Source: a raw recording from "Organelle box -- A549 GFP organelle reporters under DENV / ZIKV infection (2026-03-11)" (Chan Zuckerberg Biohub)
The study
Live A549 human lung adenocarcinoma cells, each well carrying one GFP-tagged organelle marker (six in all), were imaged every 6 h on a spinning-disk confocal in two uninfected wells, a Dengue-virus well and a Zika-virus well. For this marker the collection has 9 Dengue fields (C3), 9 Zika fields (D3) and 17 uninfected fields (A3, B3), with shared layout and fixed contrast so they can be compared. Fields of one well may overlap and are not independent replicates.

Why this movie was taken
It is one Dengue-well field (C3), not selected for what it shows. Left: GFP-tagged PNPLA2, a marker for lipid droplets, as a maximum projection that may not span the whole cell depth (gamma 0.7; brightest parts can saturate). Right: label-free phase of the same field, one plane. Four frames, at 0, 6, 12 and 18 h after the first; filming began a few hours after virus was added, dose not given. Scale 0.353 µm per pixel. No channel reports which cells are infected. Cells can move, divide or detach unseen between frames; bleaching, drift and focus are uncorrected.

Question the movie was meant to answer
In a well given Dengue virus, do the PNPLA2-GFP signal and the cells' appearance in phase change over 18 h, and if so, how and in which cells?

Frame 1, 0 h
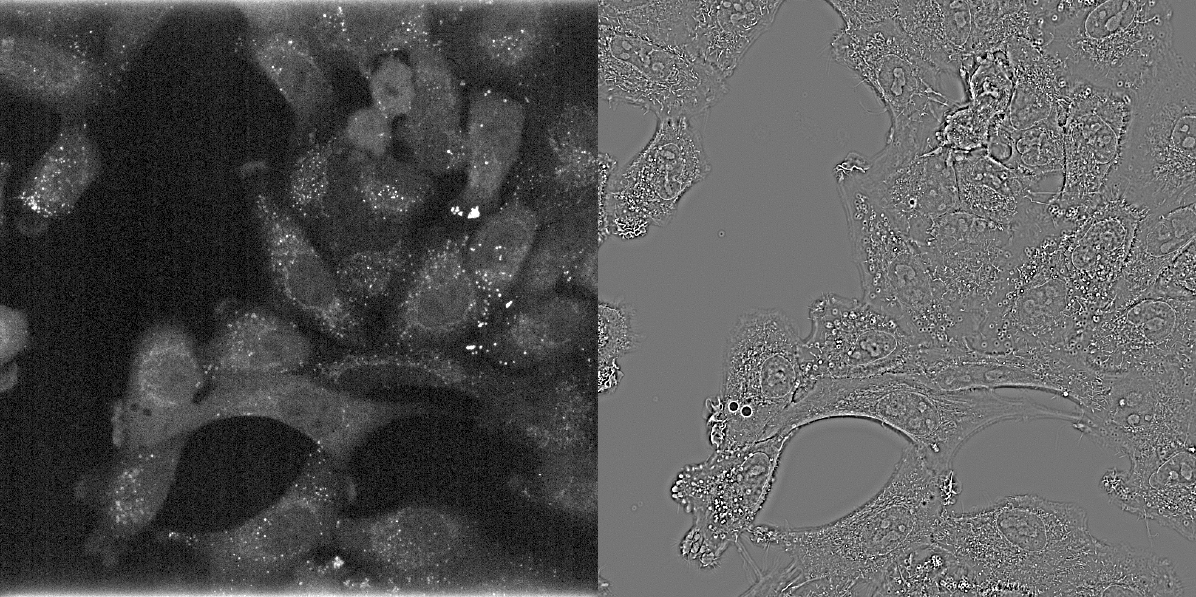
These A549 lung carcinoma cells store surplus fatty acids as triglyceride in lipid droplets, and PNPLA2 (ATGL) is the lipase that takes the first step in releasing them. From other work, it moves between the ER or cytosol and droplet surfaces, where CGI-58 activates it. Its GFP tag therefore reports where the enzyme sits, not how fast it works or how much fat is stored. Dengue replicates on remodelled ER membranes and its capsid binds droplets, but its effect on them differs between cell types: in hepatocytes lipophagy depletes them to fuel replication (PMC3185800), while in BHK cells infection tripled their number by 48 h (PMC2760139). The experiment asks whether this lipase pool shifts as infection proceeds.

Now, a few hours after virus was added, the cells form a spread, incomplete sheet, with stretched cells bridging open gaps and nuclei and nucleoli distinct in phase. PNPLA2 is divided between a diffuse pool and fine puncta, probably small droplets, scattered or clustered in the cytoplasm beside the nucleus. Cells differ: some are rich in puncta, others almost uniformly diffuse. Two small, contracted, refractile cells lie side by side with equal, mostly diffuse PNPLA2; they could be recently divided daughters that have not respread, or poorly attached cells. A cell at the edge of the sheet holds two round bodies about 3 µm across that exclude the marker, possibly vacuoles. Very bright clumps near cell borders may be aggregates or debris. None of this identifies infected cells.

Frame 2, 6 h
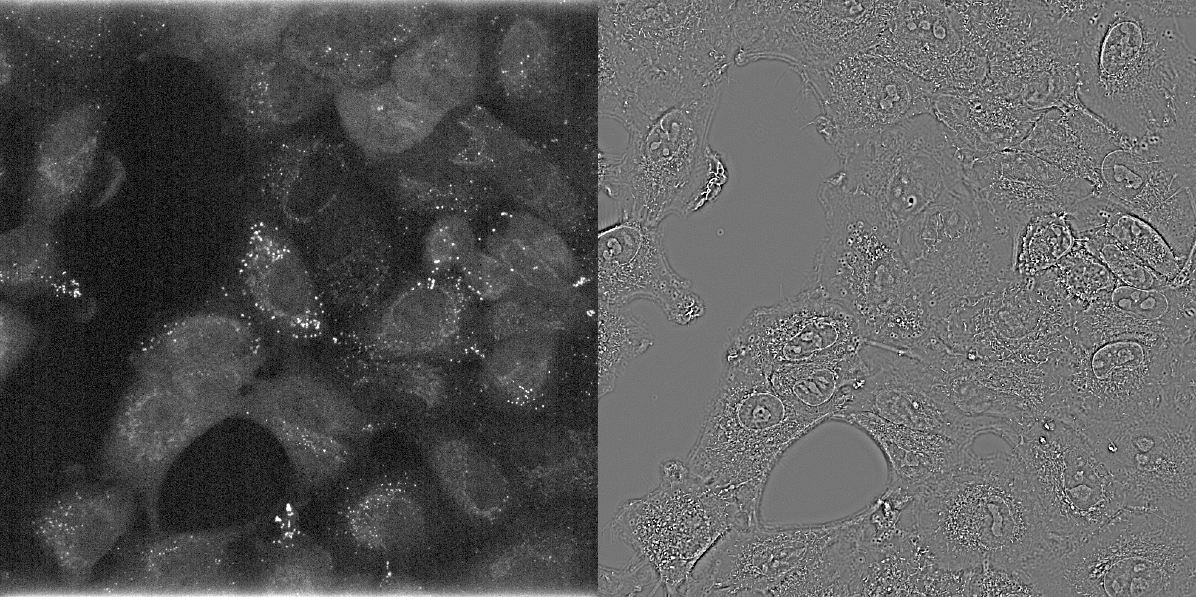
The lipase pool has become more concentrated on discrete structures in some cells, not across the sheet. The clearest case is an elongated cell near the centre, probably the same one as before: it has about as many puncta as at 0 h, but they are larger and roughly twice as bright, packed at both ends of the cell around a still-diffuse middle. Several other cells also carry bright puncta at the cell edge or beside the nucleus, while some neighbours stay almost uniformly diffuse. Existing droplets that grow, cluster, or recruit more PNPLA2 would all look like this, and focus may contribute. Over the rest of the sheet, distinct puncta per area of cells are only about a fifth fewer, within the range of fall seen in uninfected fields over the same interval, so there is no sign yet of widespread droplet consumption.

The cells remain motile and adherent: they have halved the uncovered area and nearly closed the smaller gap, while the neighbouring one persists. Where the contracted pair stood, two well-spread neighbouring cells now carry diffuse PNPLA2 at almost the same level, so the pair has probably respread rather than died. Other refractile cells now sit elsewhere in the sheet. The two round bodies are no longer evident. Widespread rounding or detachment is not seen.

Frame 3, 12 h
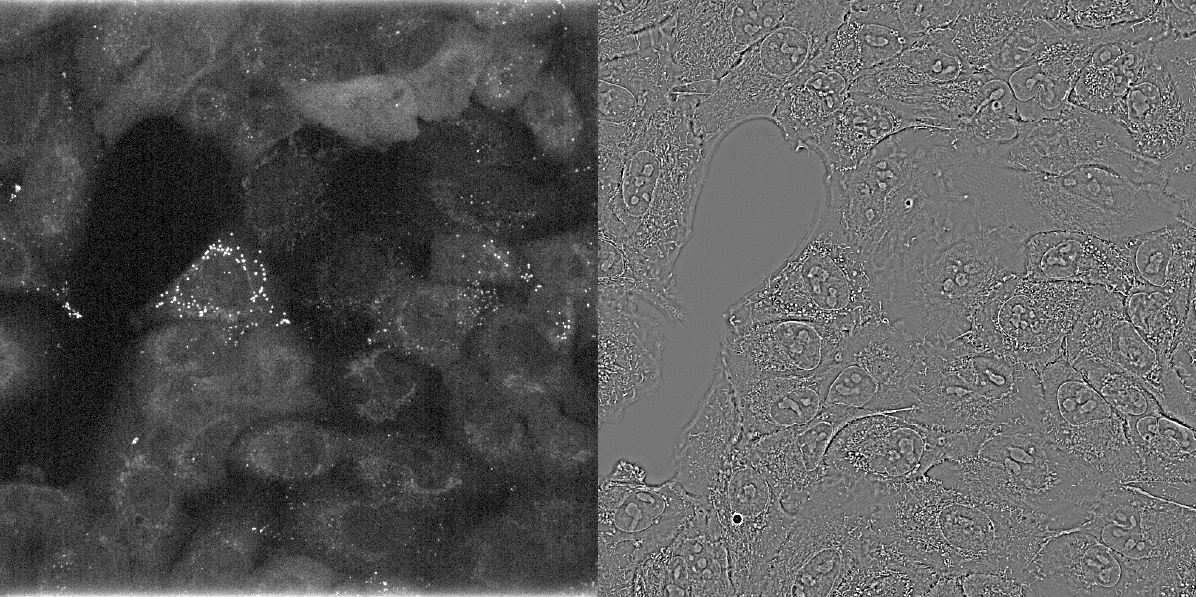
The lipase distribution is diverging between cells. In the punctum-rich cell, probably the one followed earlier, PNPLA2 stays concentrated on discrete round bodies, but these have redistributed from two end clusters into a loose ring around the nucleus as the cell spread into a triangle at the gap edge. Droplets probably moved with the cytoskeleton as the cell changed shape. The bodies tend to coincide with dense grains in phase, which fits droplets without proving it.

Most of the sheet goes the other way: outside that cell, distinct puncta per area of cells have halved since 6 h, while the diffuse pool is retained. Over the whole field the density is now about half that at 0 h, whereas three uninfected fields keep about 80–90% of theirs. Droplet consumption, PNPLA2 leaving droplets, focus or cell turnover could each contribute. Bleaching or spreading alone fits poorly: the diffuse signal has not fallen, one cell stays bright, and an uninfected field that filled in as quickly lost far less. Lipophagy driven by Dengue is possible but untested here.

The cells have closed the smaller gap and narrowed the large one, and the refractile cells are no longer conspicuous, so the sheet shows no broad cytopathic damage.

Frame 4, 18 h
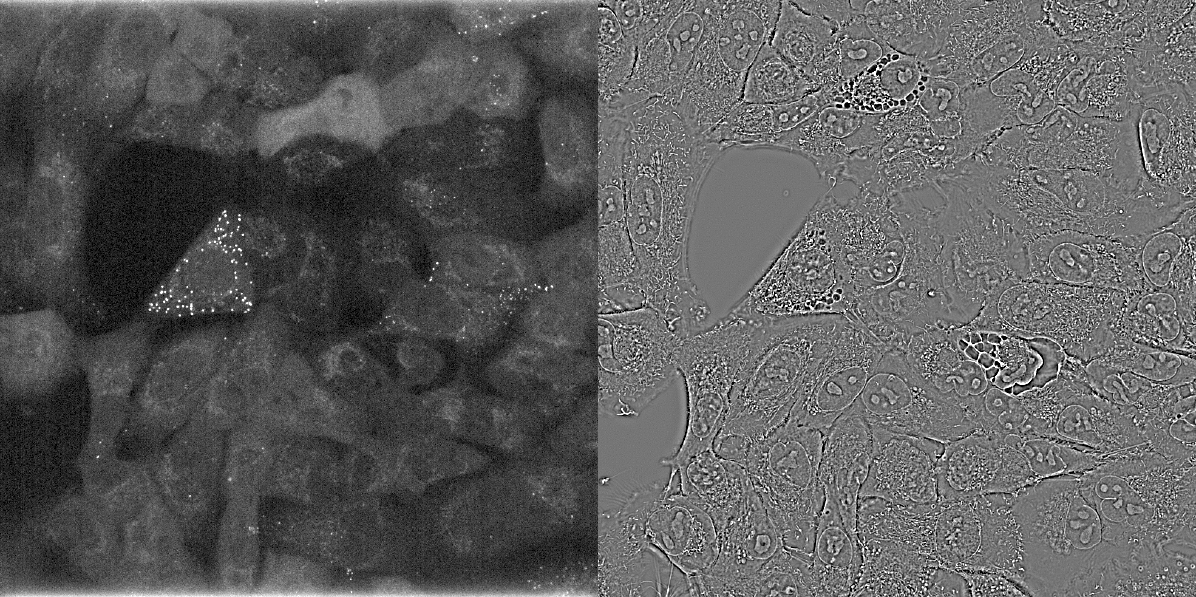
Two cells have newly become heavily vacuolated, the first clear change in cell appearance. In one, near the top of the sheet, round vacuoles fill the cytoplasm and wrap around the nucleus; the other, right of centre, is packed with larger, partly merged ones up to 3–4 µm across and a long curved one. The vacuoles are dilute in phase and exclude PNPLA2 rather than being coated by it, so they are probably fluid-filled, swollen endosomes, lysosomes or ER rather than giant droplets. Zika drives ER-derived vacuolation in other cells (PMC6971992), but here infection, stress or early death are all possible.

The punctum-rich cell keeps its lipase on a similar number of bright bodies. They still lie around the nucleus, toward the margins and corners, as its edges straightened, with no clear further move outward. It too now has a few small vacuoles in phase, mainly near one corner. Elsewhere puncta have thinned again, leaving diffuse PNPLA2: per area of cells the field now has about a third of its 0 h density, against about 60–75% in three uninfected fields. This widespread loss of lipase-marked puncta may mean fewer droplets or lipase leaving them.

Cells have bridged the narrow part of the large gap, splitting it in two. The sheet remains adherent, so any obvious damage is confined to single cells. No comparably vacuolated cell appears in those uninfected fields at this time, but such cells are too rare here to call them viral.

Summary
PNPLA2 (ATGL) starts triglyceride breakdown at droplet surfaces, so its GFP tag shows where the lipase sits, not its activity. At 0 h the A549 cells divided it between a diffuse pool and fine puncta, common in many cells of an open, gapped sheet. By 6 h one elongated cell had concentrated it on larger, brighter bodies at both ends, while neighbours varied and a contracted pair had probably respread. By 12 h the punctum-rich cell, probably the same one, had spread at the gap edge with its bodies loosely ringing the nucleus, and it kept that arrangement at 18 h. Meanwhile most other cells lost distinct puncta over a retained diffuse pool, though some on the right kept bright ones: per area of cells, punctum density fell by about half by 12 h and two-thirds by 18 h. Droplet consumption, lipase release, focus and cell exchange could all contribute. The sheet filled most of its gaps and stayed attached. At 18 h two cells were heavily vacuolated, and the punctum-rich cell had a few small vacuoles.

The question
Yes, both change, but neither can yet be assigned to Dengue. PNPLA2 moved from widespread fine puncta (0 h) toward far fewer in most cells (12 and 18 h), while one cell gained and kept bright bodies (6, 12 and 18 h). At 18 h this field had about a third of its initial punctum density; another Dengue field had about a quarter and a Zika field under half, whereas three uninfected fields kept 62–75%. Crowding or time thus accounts for some loss, but an uninfected field that became nearly as full lost only a third. In phase, the sheet filled in and conspicuous vacuoles appeared in two cells only at 18 h. Severely vacuolated or blebbing cells also appear at 18 h in the other Dengue and Zika fields, but no comparable vacuolation in the three uninfected ones. Broad rounding or detachment did not occur. The difference fits a viral effect, but it rests on few fields from single infected wells, no channel identifies infected cells, and cell identity across 6 h is inferred. Replicate wells with viral-protein and neutral-lipid staining are needed.

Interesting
1. Lipase abundance and droplet targeting seem uncoupled. A strongly diffuse cell near the top at 12 and 18 h has few puncta, whereas the triangular cell has many over a diffuse pool little more than half as bright. Droplet supply or CGI-58 may limit targeting, or abundant lipase may itself consume droplets, as overexpressed ATGL-GFP shrinks them in HeLa cells (PMC3138737). The contrast is clear, the cause uncertain. Test: stain neutral lipid and CGI-58, then feed oleate.

2. The punctum-rich cell's bodies leave two end clusters at 6 h for a loose ring around the nucleus at 12 h, then hold about the same distance from it through 18 h. Starvation disperses droplets along microtubules in Vero cells (PMC4446796); here, shape change may suffice. Moderately sure of the redistribution, unsure of the mechanism. Test: image every few minutes with neutral-lipid and microtubule labels, with and without nocodazole.

3. In the right-hand vacuolated cell at 18 h, a large curved vacuole that excludes PNPLA2 borders a rounded body containing a nucleus, granular cytoplasm and diffuse PNPLA2. It could be a cell engulfed by its neighbour, or the cell's own body hemmed in by merging vacuoles. A cell ringed by vacuoles also appears in the Zika field at 18 h. Low confidence in engulfment. Test: z-stacks with membrane, LAMP1 and nuclear labels, plus viral staining, counting such cells in uninfected wells.

